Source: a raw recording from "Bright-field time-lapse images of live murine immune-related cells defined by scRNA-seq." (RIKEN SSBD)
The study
Single live mouse cells were filmed in bright field, then isolated by an automated cell picker and profiled by single-cell RNA sequencing, which gave each cell its type. One set covers three cell lines (T cell, leukemia, hematopoietic progenitor); the other covers primary blood CD4+ T, CD8+ T and B cells.

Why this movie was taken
It is one of many recordings in a collection linking label-free images to sequencing-defined cell types; it was not chosen for any event. The central cell was typed as T cell line; the three lines were probably imaged as a mixture (inferred from the file name). Any other cell in view is of unknown type. Greyscale transmitted light, one focal plane, Nikon Ti2-E, 20x objective; brightness is optical contrast and depends on focus, not a reporter. 30 frames, 1 min apart, 0 to 29 min. The field is 32 x 32 µm, enlarged 4x to 0.08 µm per pixel, with fixed contrast and no frames dropped or averaged. The crop appears re-centred on the cell in each frame, so travel cannot be read and surroundings may shift. No treatment is recorded; medium, temperature and substrate are unknown.

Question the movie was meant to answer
What do the shape, outline and internal texture of this cell look like over 29 minutes, and do they or its contacts with anything nearby change?

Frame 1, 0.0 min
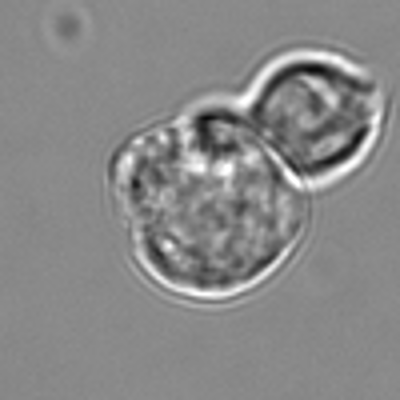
The central cell, typed by its transcriptome as a T cell line, is a proliferating lymphoid cell about 15 µm across, much larger than a typical resting blood T cell. In such cells, actomyosin under the membrane sets the outline: even cortical tension rounds the cell, while local weakening lets pressure push out a bleb and local actin polymerization spreads a thin lamella. Adhesion receptors can hold neighbours together, with or without signalling. Nothing is labelled, so the film tests only what refractive contrast can show: whether outline, granules and contact stay put or remodel over 29 minutes.

At the start the cell is not a simple sphere. Its far side from the neighbour is round and taut, but one flank extends as a low, thin-edged lobe filled with granules, and a smoother dome rises beside the neighbour. These could be protrusions or blebs; one frame cannot say whether they are growing. The coarse interior probably combines vesicles, mitochondria and nuclear texture, with no clear nuclear border.

A smaller cell of unknown type, roughly 10 µm long with a smoother interior, presses against it along a flattened interface of about 5 µm. This could be adhesion, simple crowding or daughters of a past division; the size difference makes recent equal division less likely.

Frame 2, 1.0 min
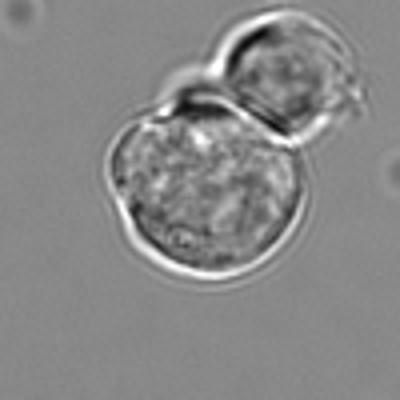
Both cells are remodelling their edges within a minute while staying attached, so the cortex is active but the contact holds. In the T-line cell, the granular flank lobe has broadened and blended into a rounder body. Cortical contraction probably drew it in, as myosin does in other lymphoid cells, though a small focus shift could also soften its granules.

The dome beside the neighbour persists, but a sharp curved boundary now separates it from the granular cytoplasm. It could be a bleb, with organelles held back at its base. However, that boundary runs on into the cell–cell interface, so the dome may instead be a thin protrusion of the neighbour lapping over the T-line cell; the first note's assignment of it to the T-line cell is therefore uncertain.

The neighbour's far edge, smooth before, is now thin and ragged with small projections, consistent with actin-driven ruffling away from the contact. The flattened interface is still about 5 µm long, which fits adhesion but does not show signalling.

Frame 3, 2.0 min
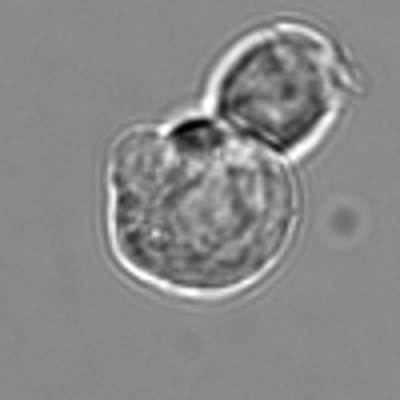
The T-line cell is exchanging one bulge for another. The dome beside the neighbour has sunk to a low, dark cap, and its sharp inner boundary has gone. This fits a bleb being retracted: in other cells, actin and myosin reassemble under a bleb membrane and pull it back within a minute or two. A notch now separates the cap from the neighbour, which favours the dome belonging to the T-line cell and weakens the lapping-protrusion idea, though a withdrawn flap is not excluded.

Next to the cap, a thin-edged, granule-filled shoulder about 4 µm wide now bulges out above a slight indentation in the flank. Contraction elsewhere may have pushed cytoplasm there, or local actin may be spreading it. The rounding reported at 1 min was therefore brief.

The neighbour's ragged edge has gathered into a narrow fold on its far side, and its body is more angular. The flat interface persists, so the adhesion tolerates remodelling in both cells.

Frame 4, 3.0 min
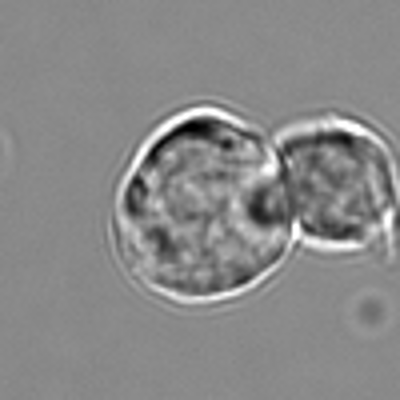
The neighbour swings about 45° around the T-line cell without letting go, and the narrow fold on its far side turns with it. The T-line cell gives little sign of turning as well: its free margin is still darkest where the cap lay at 2 min, and dark spots remain on the same flank. The contact therefore may have slid or rolled over that cell, through crawling by the neighbour or drift in the medium, although a turn of the pair as one unit is not excluded, because the restless outline offers no firm landmark. The interface is still roughly 6 µm long, so the contact withstood the swing, which makes simple crowding a poorer explanation than adhesion.

The T-line cell has meanwhile drawn in its granular shoulder and indentation. Its flank is now a smoother, broad dome, probably through renewed cortical contraction, although tilt during the swing could contribute.

A dark, rounded structure about 3 µm wide now lies against the contact on the T-line side. It could be a vacuole, the earlier cap seen from another angle, or a protrusion from either cell lying above or below the focal plane.

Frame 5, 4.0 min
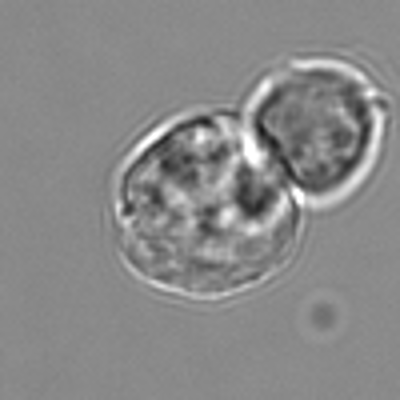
The pair stays attached while the neighbour swings roughly another 25–30° around the T-line cell, back the way it came. Its fold has shrunk to a small knob, and its angular body has become round, probably because renewed cortical tension drew the protrusion in. If the knob is the old fold, it has turned about twice as far as the pair axis, so the neighbour may be rolling or reshaping at the contact; a rigid-unit turn fits this interval poorly too. The interface remains straight and about 5 µm long.

The T-line cell has become two-sided. Coarse granules occupy the half next to the contact, while the opposite flank is a paler, finer-textured, thin-edged crescent, starting at a small notch. This could be a spreading lamella or broad bleb that excludes organelles, though tilt or focus could also expose a different layer.

The dark structure persists at the contact, now deeper and partly rimmed. Its persistence there favours a pocket or overlapping protrusion over a free vacuole, but does not settle it.

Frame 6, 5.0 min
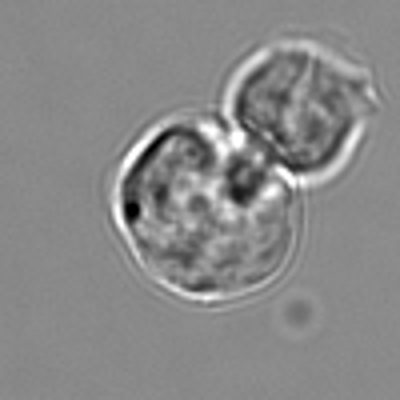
The neighbour is protruding again from its far side while its grip on the T-line cell holds. The small knob there has widened into a thin, pointed flap with a folded edge, probably actin-driven ruffling, so the rounding at 4 min was brief. A pale crease also crosses its body, either a surface fold or a nuclear groove coming into focus. The pair axis has turned only about 10–15°, slower than before, and the interface remains straight and about 5 µm long.

In the T-line cell, the dark, rimmed structure has shifted with the contact. This favours a pocket or protrusion tied to the junction over a free vacuole, although a vacuole held there is still possible. Beside it, a smooth, dark-bordered lobe now stands apart from the contact, perhaps through local contraction or an exposed nuclear edge.

Coarser texture reaches the formerly pale crescent, weakening the idea of a lasting organelle-free lamella or bleb. The small dark body at the notch is now much darker, but a dense granule and a membrane fold could both look this way, and focus affects either.

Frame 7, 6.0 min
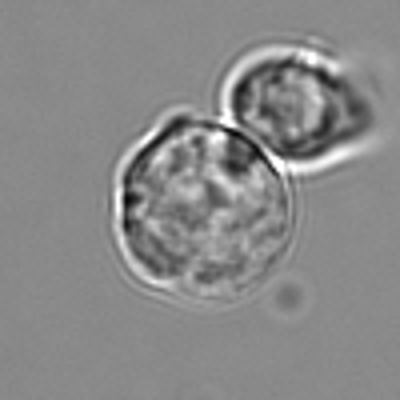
The T-line cell has rounded up beneath the contact while its neighbour stretches away from it. The deep cleft and separate lobe seen at 5 min have merged into one continuous, convex margin, leaving only a small bump beside the contact. Cytoplasm probably refilled an indented region as local contraction relaxed, although a focus or tilt change could hide part of the cleft. The dark structure is smaller and lies just beneath this sealed edge, so an open pocket is now less likely; a vacuole or an overlapping fold remains possible.

The neighbour has changed from round to pear-shaped, its flap now a blunt taper leading away from the T-line cell. Actin-driven extension with contraction of the body would produce this polarity, but one interval does not show migration. The cells still touch, yet their interface is more curved and a bright wedge opens at one end, perhaps early loosening.

The flank's very dark body has become two fainter patches, which favours a membrane fold over a single dense granule.

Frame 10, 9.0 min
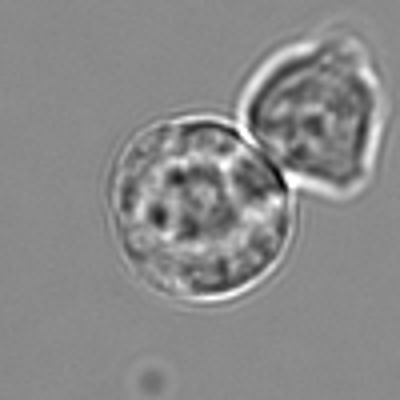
The T-line cell has rounded into a nearly smooth sphere about 14 µm across while its neighbour keeps reshaping. Even cortical tension would explain the loss of bumps, although tilt may help. At 7 min the neighbour flattened into a cap with a thin skirt over the T-line cell, and the pair axis swung on by about 50° in the direction it had turned at 4 and 5 min. By 8 min that swing had reversed and the neighbour had elongated, and it is now angular. Rocking in the medium or crawling by the neighbour could cause such swings.

The dark structure followed the contact both ways. At 8 min it reached several micrometres inward, apparently continuous with the neighbour, and now it is shallower. This favours a neighbour protrusion indenting or overlapping the T-line cell over a free vacuole, but a T-line fold remains possible. The close contact at 8 min argues against the progressive loosening suggested at 6 min, though bright gaps again flank the interface.

Granules now surround a rounded central zone 5–6 µm wide, perhaps nuclear texture or simply a different focal level.

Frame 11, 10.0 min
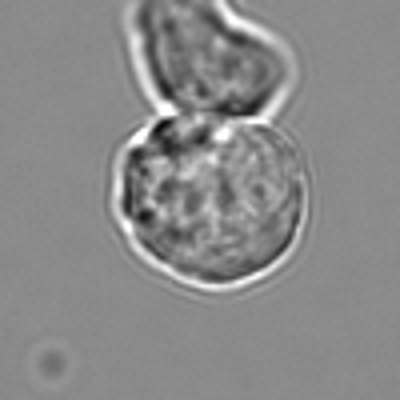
The attachment survives another abrupt swing: the neighbour has moved about 50° around the T-line cell while stretching away from it. Its broad base grips the T-line cell and a narrower, slightly bent extension leaves the field. Actin-driven extension could produce this polarity, with crawling or drift causing the swing. Because a dark granule in the T-line cell stays on the same flank, if it is the same one, the contact probably moved over that cell rather than both turning as a unit.

The dark structure again follows the contact, now as several patches at one end. This still favours an overlapping fold, but its owner is unclear.

The T-line cell's even rounding was brief. It is broader than long, with a flattened, indented shoulder beside the contact and coarse granules on that side. The opposite side is a paler, thin-edged dome with finer texture, as at 4 min. Uneven cortical tension could segregate the contents this way, but tilt could too. The central zone seen at 9 min has lost its outline, so its nuclear reading is weaker.

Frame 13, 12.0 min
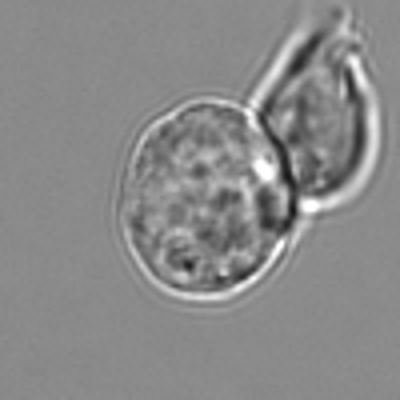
The contact broadens as the neighbour swings further around the T-line cell, about 15° in the first minute and 40° in the second. At 11 min the neighbour pulled its extension into a domed cap with a ragged skirt. It is now teardrop-shaped, with a frayed, probably ruffling tip pointing away from a broad base. The interface has become one continuous curved line of roughly 8 µm where a bright gap had run along part of it. This suggests closer apposition, more consistent with adhesion than with progressive detachment, although focus affects the gap.

The T-line cell briefly bulged a granular lobe beside the contact, with an indentation on its flank, then smoothed into an oval, probably by cortical contraction. Its dark granule, if the same one, moved opposite to the neighbour, as sliding of the contact would produce. But the dark structure also changed ends, from beneath one edge of the contact at 11 min to the other at 12 min, so both landmarks look mirrored across the pair axis. A roll of the whole pair about that axis would do the same, and one focal plane cannot tell the two apart.

A pale band now separates much of the dark structure from the interface. A junction-held vacuole thus regains some weight against a neighbour protrusion, though an out-of-focus fold remains possible.

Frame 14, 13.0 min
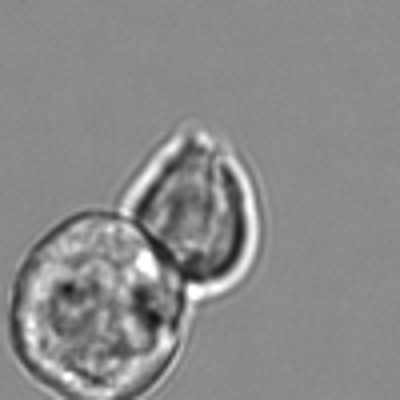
The pair stays attached while the neighbour shortens and the contact contracts. The neighbour's frayed tip has become a small blunt point and its body has shortened to about 13 µm, probably as actin ruffles collapsed and cortical contraction drew them in. A longitudinal fold or nuclear groove now crosses its interior. The interface has straightened and shrunk to roughly 6 µm, so the broadening at 12 min was transient.

The axis turned only 10–15°, and the bright spot and dark structure inside the T-line cell turned by a similar amount. This interval therefore fits a rigid-unit turn better than sliding. The dark structure now lies 2–3 µm inside the T-line edge, beyond the end of the interface, which favours a T-line vacuole or fold over a neighbour protrusion.

The T-line cell remains nearly round. Its rim contrast has inverted while the neighbour's has not, suggesting tilt or a height change, so its texture change may not be remodelling. The crop now centres on the neighbour, making it less certain which cell was sequenced.

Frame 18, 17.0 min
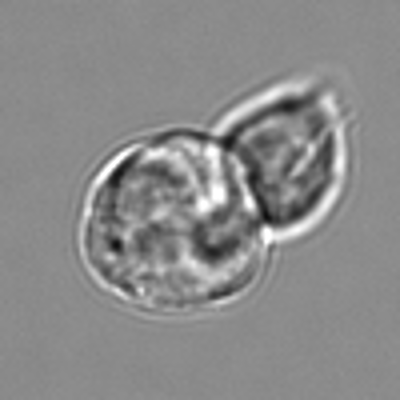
The neighbour runs a quick protrusion cycle while its grip on the T-line cell holds. By 14 min its blunt tip had opened into a ridged veil; at 15 min its body was compact and fine spikes splayed from the far end. These were mostly gone at 16 min, and it is now elongated again, with a longitudinal fold. Actin bundles in a ruffle, then collapse, would explain this.

The contact stays about 6–7 µm long, bowing into the neighbour at 16 min. A small ringed granule, if the same one, moved about 55° around the T-line cell between 14 and 16 min while the pair axis changed by less than 10°, so that cell probably rolled or its interior streamed beneath the contact. In the last minute the granule and the pair axis turned together, by about 14°.

The T-line cell showed a small lobe beside the junction at 14 min, gone by 15 min, perhaps a bleb; but its rim contrast inverted and reverted over the same two steps, so a height change may have exposed and then hidden it. The dark structure was a 3 µm ring at 15 min, deeper at 16 min with a bright cleft leading from the contact, and now a crescent. That cleft restores weight to a membrane fold over the vacuole favoured at 13 min.

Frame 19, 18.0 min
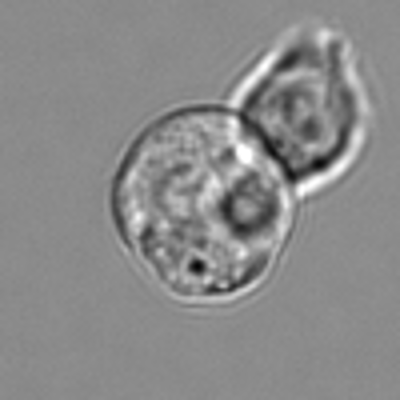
The pair turns by only 10–15°, and most of what can be followed in the T-line cell turns with it, except one granule. The dark structure moved about 20° in the same direction, staying near the contact, and the coarse texture as a whole fits a turn of similar size. The small dark granule, if the same one, lies about 60° further around the cell. Streaming of that granule could explain this, but a fainter dark spot sits near where a rigid turn would have carried it, so a second granule may instead have come into focus.

The dark structure's crescent has closed into a ring about 4 µm across with a pale centre. The bright cleft has shrunk to a spot at the junction. This shifts weight back toward a junction-associated vacuole, though an end-on fold remains possible.

The T-line cell is rounder, with a smooth dome of fine texture beside the contact and coarse granules at the opposite side. Cortical tension may have evened out, but its rim contrast changed, so tilt may contribute.

The neighbour keeps a straight interface of about 6–7 µm and a tapered far end, now forked, probably by continued ruffling. A pale arc in its body may mark the nucleus.

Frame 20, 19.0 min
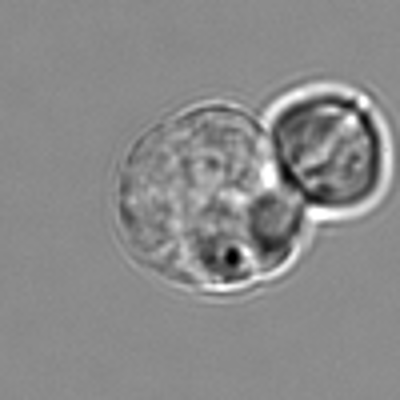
The neighbour pulls in its forked taper and rounds up to about 9 µm across without releasing the T-line cell, probably as ruffle actin collapses and cortical tension returns. Only a small bright knob remains at its far side, and a long fold or nuclear groove crosses its body. The interface is still 6–7 µm long but now bent.

The pair axis turned about 20°, and the dark structure and the bright spot beside the junction turned with it. The T-line cell's black granule, if the same one, moved about 25° the opposite way. That argues against a simple turn within the focal plane and suggests the dark structure is tied to the junction while other contents flow or roll, although a roll of the pair about its own axis could also shift the granule.

The T-line cell's rounding was brief: shallow notches now divide its margin into broad lobes, probably through uneven cortical tension. The dark structure lies inside one lobe, against the margin, and its pale centre has dulled. A surface fold or bleb overlying the cell therefore regains weight against the vacuole favoured at 18 min, although the fainter rim suggests tilt or focus may contribute.

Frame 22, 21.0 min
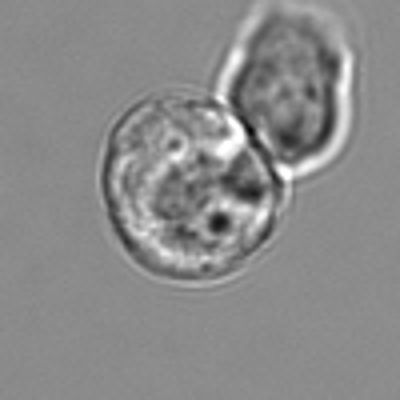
The neighbour re-extends and sweeps its free end around while its grip on the T-line cell holds. By 20 min it has lengthened from compact to more than 10 µm, narrowing toward a blurred, veil-like tip, probably through renewed actin-driven protrusion. A minute later it is broader, and its long axis has pivoted roughly 70°. The pair axis turned only about 25° in all and the interface barely reoriented, staying straight at 7–8 µm, so the body hinged on a stable contact, perhaps by crawling or bending.

The T-line cell became angular, with a corner beside the junction, then nearly round, consistent with cortical tension evening out. Its rim contrast inverted meanwhile, so a height change may explain the newly visible central zone, possibly nuclear.

The dark structure flattened into a crescent in that corner, then lay deeper as a wedge behind a pale band. Following the junction this way, it fits a deformable T-line vacuole or infolding better than a surface bleb. The black granule, if the same one, moved toward the junction, then inward, again independently of the pair.

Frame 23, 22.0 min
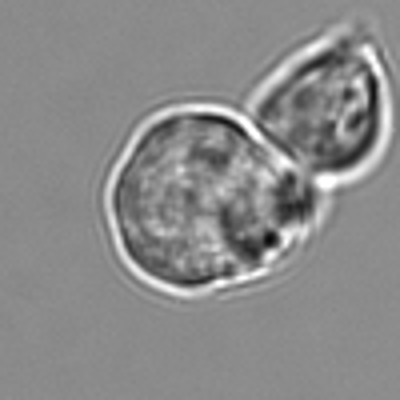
The T-line cell breaks its round symmetry and pushes a broad lobe out beside the junction, lengthening from about 14 to 17 µm. A notch marks the lobe's base, and its thin, soft margin contrasts with the taut rim of the main body. Local cortical weakening or actin-driven spreading could produce it. The black granule, if the same one, has moved outward into the lobe, so cytoplasm probably flowed in, which fits an organelle-free bleb poorly. The main body's rim contrast has inverted again, so tilt may exaggerate the asymmetry and could explain why the central zone vanished.

The dark wedge has become a patch at the lobe's margin near the contact's end, with a separate dark arc at the lobe's base. This favours membrane folding over a single vacuole, without settling it.

The neighbour has shortened into a teardrop with a frayed tip, its long axis swinging about 30° while the pair axis turned only about 10°. The interface stays straight at roughly 7 µm, consistent with hinging on a stable contact.

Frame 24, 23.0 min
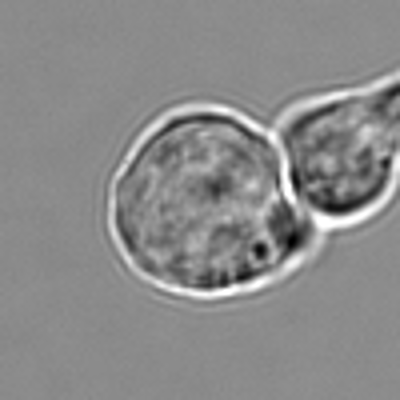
The T-line cell keeps its enlarged, asymmetric form while the lobe beside the junction blends into the body. The basal notch and the dark arc there have gone, leaving a nearly continuous convex margin with a low corner beside the junction. The cell is still about 17 µm long and no smaller in outline, so the notch filled as cytoplasm or membrane spread across it, rather than the lobe being pulled back. The arc's disappearance fits a temporary fold at the lobe's base, though tilt could hide both.

The pair axis and interface turned about 15–20°, and the dark structure turned with them. The black granule, if the same one, followed by a similar amount, so this interval fits a rigid-unit turn better than most. The dark structure is now a sharper-edged wedge, 3–4 µm across, at the contact's end. That supports its tie to the junction but does not separate vacuole from fold.

The neighbour has re-extended, narrowing into a process that leaves the field, probably through actin-driven protrusion. The interface stays near 7 µm but has become bowed, with a thick bright line along most of it; this could be a narrow gap or just a focus effect, and is not evidence of detachment.

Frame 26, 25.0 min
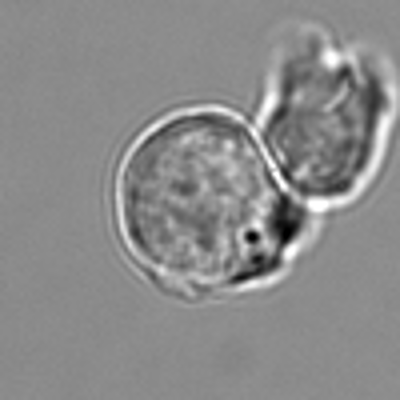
The T-line cell is separating into a taut, round body with fine texture and a granule-rich crescent beside the junction. At 24 min a notch cut into its margin, so that the granular bulge beside the junction stood out as a lobe again. By 25 min the main body is smoother, a thin, wrinkled flap lies on its margin away from the contact, and a new notch divides the crescent. Uneven cortical tension could tighten the body while membrane and organelles collect outside it, although tilt may expose the layers differently.

The neighbour repeats its cycle: it rounded up by 24 min, with a sharp fold leading to its far side, then re-extended with a ragged veil, probably through actin collapse and regrowth. Its long axis pivoted about 50°, but the pair axis turned only about 15° over the two minutes and the interface stayed about 7–8 µm long, again fitting a hinge on a stable adhesion.

The black granule, if the same one, and the dark structure barely moved. The latter now sits darker inside a thin, pale rim next to the junction, which favours a membrane fold over a vacuole without proving it.

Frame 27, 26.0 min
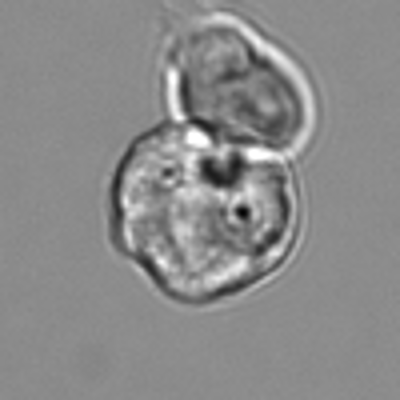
The pair turns abruptly while staying attached: the neighbour swings about 40° around the T-line cell, and that cell's black granule, if the same one, turns by a similar amount. This interval fits a largely rigid turn, through drift or crawling.

The dark structure turned about twice as far and moved inward, from the contact's end to beneath its middle. It is now a U about 3 µm wide, opening toward the neighbour between two bright patches. This shape favours an infolding at the junction, perhaps around a neighbour protrusion, over a closed vacuole. The interface has lengthened to roughly 9 µm, but the bright patches could be gaps, so tighter adhesion is not shown.

The T-line cell's division into a smooth body and granular crescent has vanished, leaving coarse texture throughout and a notch in its free flank. Its rim contrast inverted, so the separation described at 25 min may partly have reflected tilt or height.

The neighbour has drawn its broad veil into a shorter dome with a few thin strands at its far end, probably as ruffle actin collapsed.

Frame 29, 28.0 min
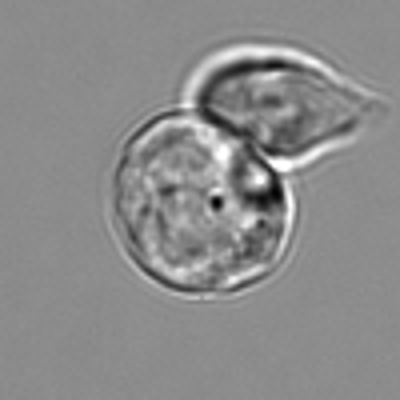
The neighbour rounds up, then re-extends in a new direction, while the T-line cell smooths and the contact holds. By 27 min the neighbour has contracted to about 9 µm, with a small knob on its far side; a minute later it is a teardrop with a frayed, probably ruffling tip, its long axis now lying obliquely across the pair axis. The pair axis hardly moved in the first minute and turned about 20° in the second, so the free end again moved much more than the attachment. The interface is back to 7–8 µm; its lengthening at 26 min was brief.

The T-line cell has lost its flank notch and is nearly round, probably through more even cortical tension. Its black granule vanished, then one reappeared near the centre, perhaps the same granule returning to focus, so its path is unreadable.

The dark U widened, then travelled further than the pair axis to the contact's end, where it is a ring with a bright centre against the margin. That weakens the neighbour-protrusion idea from 26 min; a T-line vacuole or deep fold remains possible.

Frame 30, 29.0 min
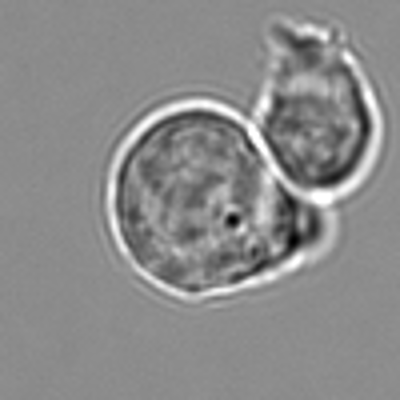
The T-line cell breaks its brief roundness by pushing a blurred, thin-edged lobe 3–4 µm out beside the junction, lengthening from about 14 to 18 µm. Local cortical weakening or actin-driven spreading could do this, although its inverted rim contrast means a height change may have exposed a lobe previously hidden. The dark structure moved outward with it, its ring now dark bands flanking a pale stripe. This favours folded membrane in a recurrent T-line protrusion over a round vacuole. In other lymphoid cells, a uropod can hold neighbours this way; calling this one is only a guess.

The neighbour's frayed tip now points about 90° from its previous direction, with a ragged veil, through pivoting or a new ruffle replacing the old. The pair axis turned only about 20° the other way, together with the interface, which stays near 7 µm.

Over 29 minutes, the contact thus outlasted repeated protrusion and rounding, consistent with adhesion, but showing neither signalling nor its molecules.

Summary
The larger cell, called T-line here, and its smaller neighbour remodel their edges within minutes yet stay attached from 0 to 29 min. In lymphoid cells, actomyosin tension rounds the cell, local cortical weakening permits blebs and actin polymerization spreads thin protrusions; that balance probably drives both cells here, although nothing labelled it.

The T-line cell starts lobed (0 min), is cleft beside the contact at 5 min and nearly round at 9 and 13 min. A bulge beside the junction is present from 22 to 25 min, changing outline but not withdrawing; the cell is round again at 27–28 min and lobed at 29 min. The neighbour repeatedly rounds (4, 15, 19, 24, 27 min) and re-extends a tapered or ragged end, mostly away from the contact.

The neighbour also swings around its partner, by up to about 50° in a minute and in both directions, in some intervals apparently as a rigid pair, in others hinging, sliding or rolling. The interface is usually 5–8 µm long. Adhesion explains its persistence better than crowding, but the molecules holding it are unknown.

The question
The movie answers the question partly. It clearly shows the outline changing, and contact persists in all 30 frames while its length, curvature and angle vary.

The texture answer is weaker. T-line rim contrast inverts repeatedly (clearly at 13, 15–16, 18, 21 and 26–28 min) while the neighbour stays bright-rimmed. The cell looks rounder and smaller when inverted, and lobes appear mostly when it is not, so height or tilt changes may exaggerate the shape changes or mimic internal rearrangement. Three lone T-line cells in sister recordings largely kept one rim polarity each, so the partner may be lifting or tilting this one. The nucleus is never securely identified.

The crop centres on the neighbour at 13–16 min but otherwise mostly follows the larger cell. Its size and coarse texture match the lone T-line cells, whereas the neighbour's tapers, knobs and ragged veils resemble a lone leukemia-line cell. That supports the assignment and suggests, from only one example, that the neighbour is a leukemia cell.

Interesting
1. The T-line cell keeps a dark structure near the contact, and lobes recur there (2, 14, 22–25, 29 min). This could be folded membrane at a uropod-like adhesive pole, where T cells concentrate adhesion receptors and ERM proteins (PMC3619129), or a vacuole. I am confident it stays near the contact, though it changed ends between 11 and 12 min, but unsure what it is. Lone T-line cells also form lobes, so contact is not required for lobing. Membrane dye with fast z-stacks, plus uropod staining (CD44, phospho-ERM), would test this.

2. The neighbour protrudes mostly opposite its attachment, with rounding roughly 3–11 min apart. The contact may anchor its rear, but the lone leukemia-line cell also extends a ruffled end opposite a knob and rounds briefly, so this behaviour may be intrinsic and only oriented by adhesion. Lifeact and myosin reporters in typed cells, alone and paired, with Arp2/3 or ROCK inhibitors, would test it.

3. A black granule in the T-line cell seems to move independently of the pair axis up to 19 min, then mostly turns with it from 20 to 26 min, including the 40° turn at 26 min. The contact may have changed from sliding to firm attachment, or the pair may have rolled about its own axis early on. Confidence is low, because the granule's identity between frames is uncertain. Surface beads with labelled lysosomes and nucleus, imaged in 3D every few seconds, would separate these.

